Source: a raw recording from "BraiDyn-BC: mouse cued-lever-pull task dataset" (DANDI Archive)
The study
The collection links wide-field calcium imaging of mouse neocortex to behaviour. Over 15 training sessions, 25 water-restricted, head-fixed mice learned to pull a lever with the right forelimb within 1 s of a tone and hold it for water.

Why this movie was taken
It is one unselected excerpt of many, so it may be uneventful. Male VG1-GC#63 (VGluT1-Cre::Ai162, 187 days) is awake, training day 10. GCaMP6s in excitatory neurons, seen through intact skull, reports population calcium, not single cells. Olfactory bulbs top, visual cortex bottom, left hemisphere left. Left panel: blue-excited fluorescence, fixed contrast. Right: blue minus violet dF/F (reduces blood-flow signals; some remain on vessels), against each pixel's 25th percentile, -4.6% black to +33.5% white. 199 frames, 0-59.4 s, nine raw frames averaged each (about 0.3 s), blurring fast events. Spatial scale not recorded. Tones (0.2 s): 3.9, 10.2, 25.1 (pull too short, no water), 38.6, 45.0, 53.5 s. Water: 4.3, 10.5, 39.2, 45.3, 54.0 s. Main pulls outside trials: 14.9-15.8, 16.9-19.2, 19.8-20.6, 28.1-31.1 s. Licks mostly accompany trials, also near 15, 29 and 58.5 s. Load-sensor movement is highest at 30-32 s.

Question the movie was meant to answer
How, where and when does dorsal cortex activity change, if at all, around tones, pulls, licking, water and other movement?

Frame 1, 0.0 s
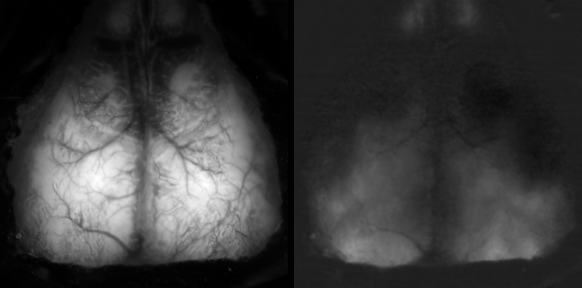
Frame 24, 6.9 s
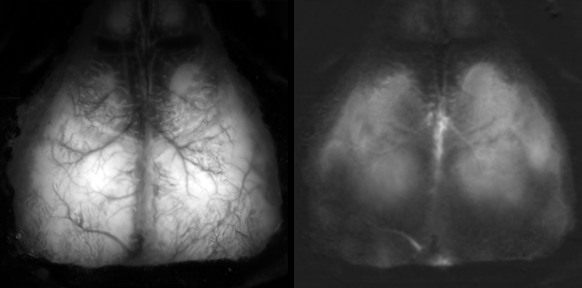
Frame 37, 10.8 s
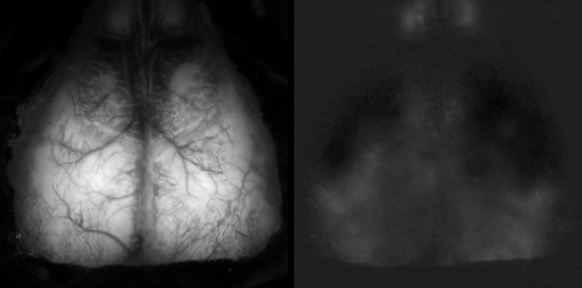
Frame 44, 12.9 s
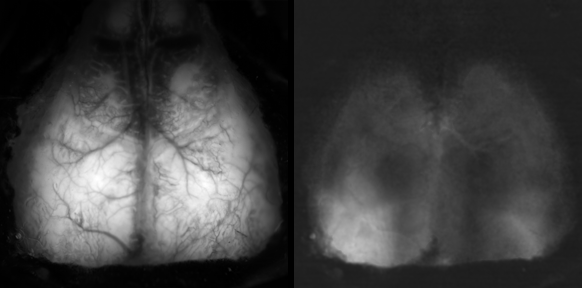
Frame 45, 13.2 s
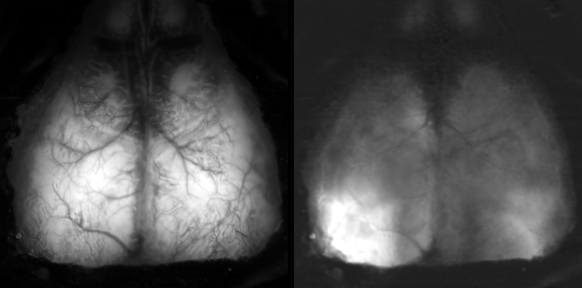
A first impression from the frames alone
Cortical episodes fit the behaviour log only if it is moved about 22 s earlier. Frames show strong frontal and limb-somatosensory episodes where no pull is listed (about 6.9, 23.7, 36.6 s) and near-silence during the listed long pull with maximal movement (about 29.4-31.5 s). The notes report pull correlation rising from about -0.1 to 0.75 after a 21.7 s shift, while five comparison recordings fit near zero offset. Widespread movement-linked activity is well established, so silence during maximal movement would be extraordinary. Inference: a synchronisation fault in this file. A best-lag search over only about 37 s of overlap can overfit, and every behavioural reading here depends on it.

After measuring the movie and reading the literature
Brain movie and behaviour log are 22 seconds apart
In this one-minute clip the mouse's brain images match the lever, lick and movement records only if those records are moved about 22 seconds earlier, so the odd link between brain and behaviour is best explained by a timing error and not by biology.

The decisive tests of cause (hardware triggers, body video, other excerpts of this session) could not be run. What follows rests on one excerpt with about 38 s of usable overlap.

When a mouse pulls a lever, frontal and limb-somatosensory cortex should brighten (established knowledge). In 5 of 5 comparison clips, two from this animal, limb-somatosensory signal peaks within 0.6 s of the listed pulls. In this clip it does not: listed pulls are unrelated to cortical signal (r about 0), and load-sensor movement is negatively related to global activity (-0.21, against 0.61-0.77 in 5 of 5 controls).

Moving the log 22 s earlier repairs this. A pull decoder trained on this mouse's two other sessions gives -0.11 with the log as given and 0.92 at 21.9 s; one trained only on other mice gives 0.85 at 21.6 s. With the same lag search, 0 of 2000 interval-shuffled logs reach 0.92 (maximum 0.77), and 3 of 3 separate windows give 21.9 s, without drift. Lick and load channels give 21.6-22.5 s.

By events, 6 of 6 testable pulls of at least 0.5 s meet decoder activity after the shift, against 5 of 11 as given. Counting every touch it is 8 of 11 against 7 of 17; the three misses are brief pulls. The supposed silence in maximal movement disappears: the 28.1-31.1 s pull belongs to the bright 6.3-9.3 s episode. The dim frames near 30 s are not silent; small frontal and lateral spots remain.

Image displacement over the skull also picks 21.9 s (0.66, p = 0.002), but this clock clearly worked in only 1 of 5 controls, and another image measure preferred -24.9 s against the load sensor. I treat these as secondary.

Averaging and blood-flow correction cannot explain it: the raw panel gives 21.6 s and both panels are synchronous. Excerpting could: a wrong pairing of images and log when the clip was cut would look identical. The same procedure gave aligned clips in five other files, so I lean to the deposited file (0.65).

Seen: a constant offset of about 21.8-22 s in this clip's testable part. Untested: its cause, its extent in the session, and cortex after 37.8 s. Lost camera frames or unequal start times are inferences.

The nearest paper opened, PMC12307678, validates synchrony in one example session; I found no mention of an offset here. What is new is only a data-quality warning for this file, and readings of this clip at the listed times should be withdrawn.

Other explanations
1. Chance alignment from searching lags in a rhythmic task: 0 of 2000 shuffles and 0 of 11 mismatched or reversed logs reach 0.92. Probability <0.01.
2. True biology, cortex silent in movement and active at rest. For: zero-lag correlations are near zero or negative. Against: both other sessions of this mouse fit at zero lag, decoders from other mice find the same lag, and image displacement agrees. <0.01.
3. Frame-rate error or gradual frame loss inside the clip: 2% drift fits worse (0.87 against 0.93), and clips taken at similar or later times in other files are aligned. <0.05 for the tested part; earlier loss remains possible.
4. Excerpt-maker's slip and not the depositors' fault: not excluded, about 0.3-0.35. Within the excerpt the two panels are mutually synchronous (raw against dF/F 0.96 at zero lag), so only the pairing of images with the log is wrong.
5. Averaging, blood-flow correction or display scaling: nine-frame averaging blurs 0.3 s, and the raw left panel gives the same 21.6 s. <0.01.

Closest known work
PMC12307678 (opened): nearest, the data source. Same task and channels; it reports motor and somatosensory activity starting close to lever pulls and robust synchrony in an example session, as in our five control clips. It does not mention an offset in this session; that is all that is left as new.
PMC13738511 (opened, only a 2031-character record): cortex-wide dynamics and cue-evoked lever pulls in mice; nothing on dataset misalignment.
PMC9671502 (not opened, abstract): cortical activity predicts self-initiated lever pulls several seconds ahead; a pre-movement signal, not a whole sequence displaced by 22 s.
PMC12330691, PMC13343579 (not opened, abstracts): DANDI/NWB reuse and conversion tools; their abstracts report no such fault.

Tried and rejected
Movement clocks from the image itself: outside-brain change gives 0.65 at 21.9 s with pulls here, but at zero lag it relates to the load sensor only in this mouse's other days (0.64, 0.38) and not in the other mice (-0.16 to -0.26). High-frequency change in the brain best matched load at -24.9 s. Signed displacement supports 21.9 s here and works on day 13 (0.61 at -0.3 s), but shows nothing on day 5 and is weak or absent in the other mice. These are supporting evidence only. Frontal signal alone peaked at -5.4 s in one control (other3, 0.44 against 0.41 near zero). A search for published misaligned recordings returned nothing relevant. Literature searches were run alongside later pixel tests, not strictly after them.

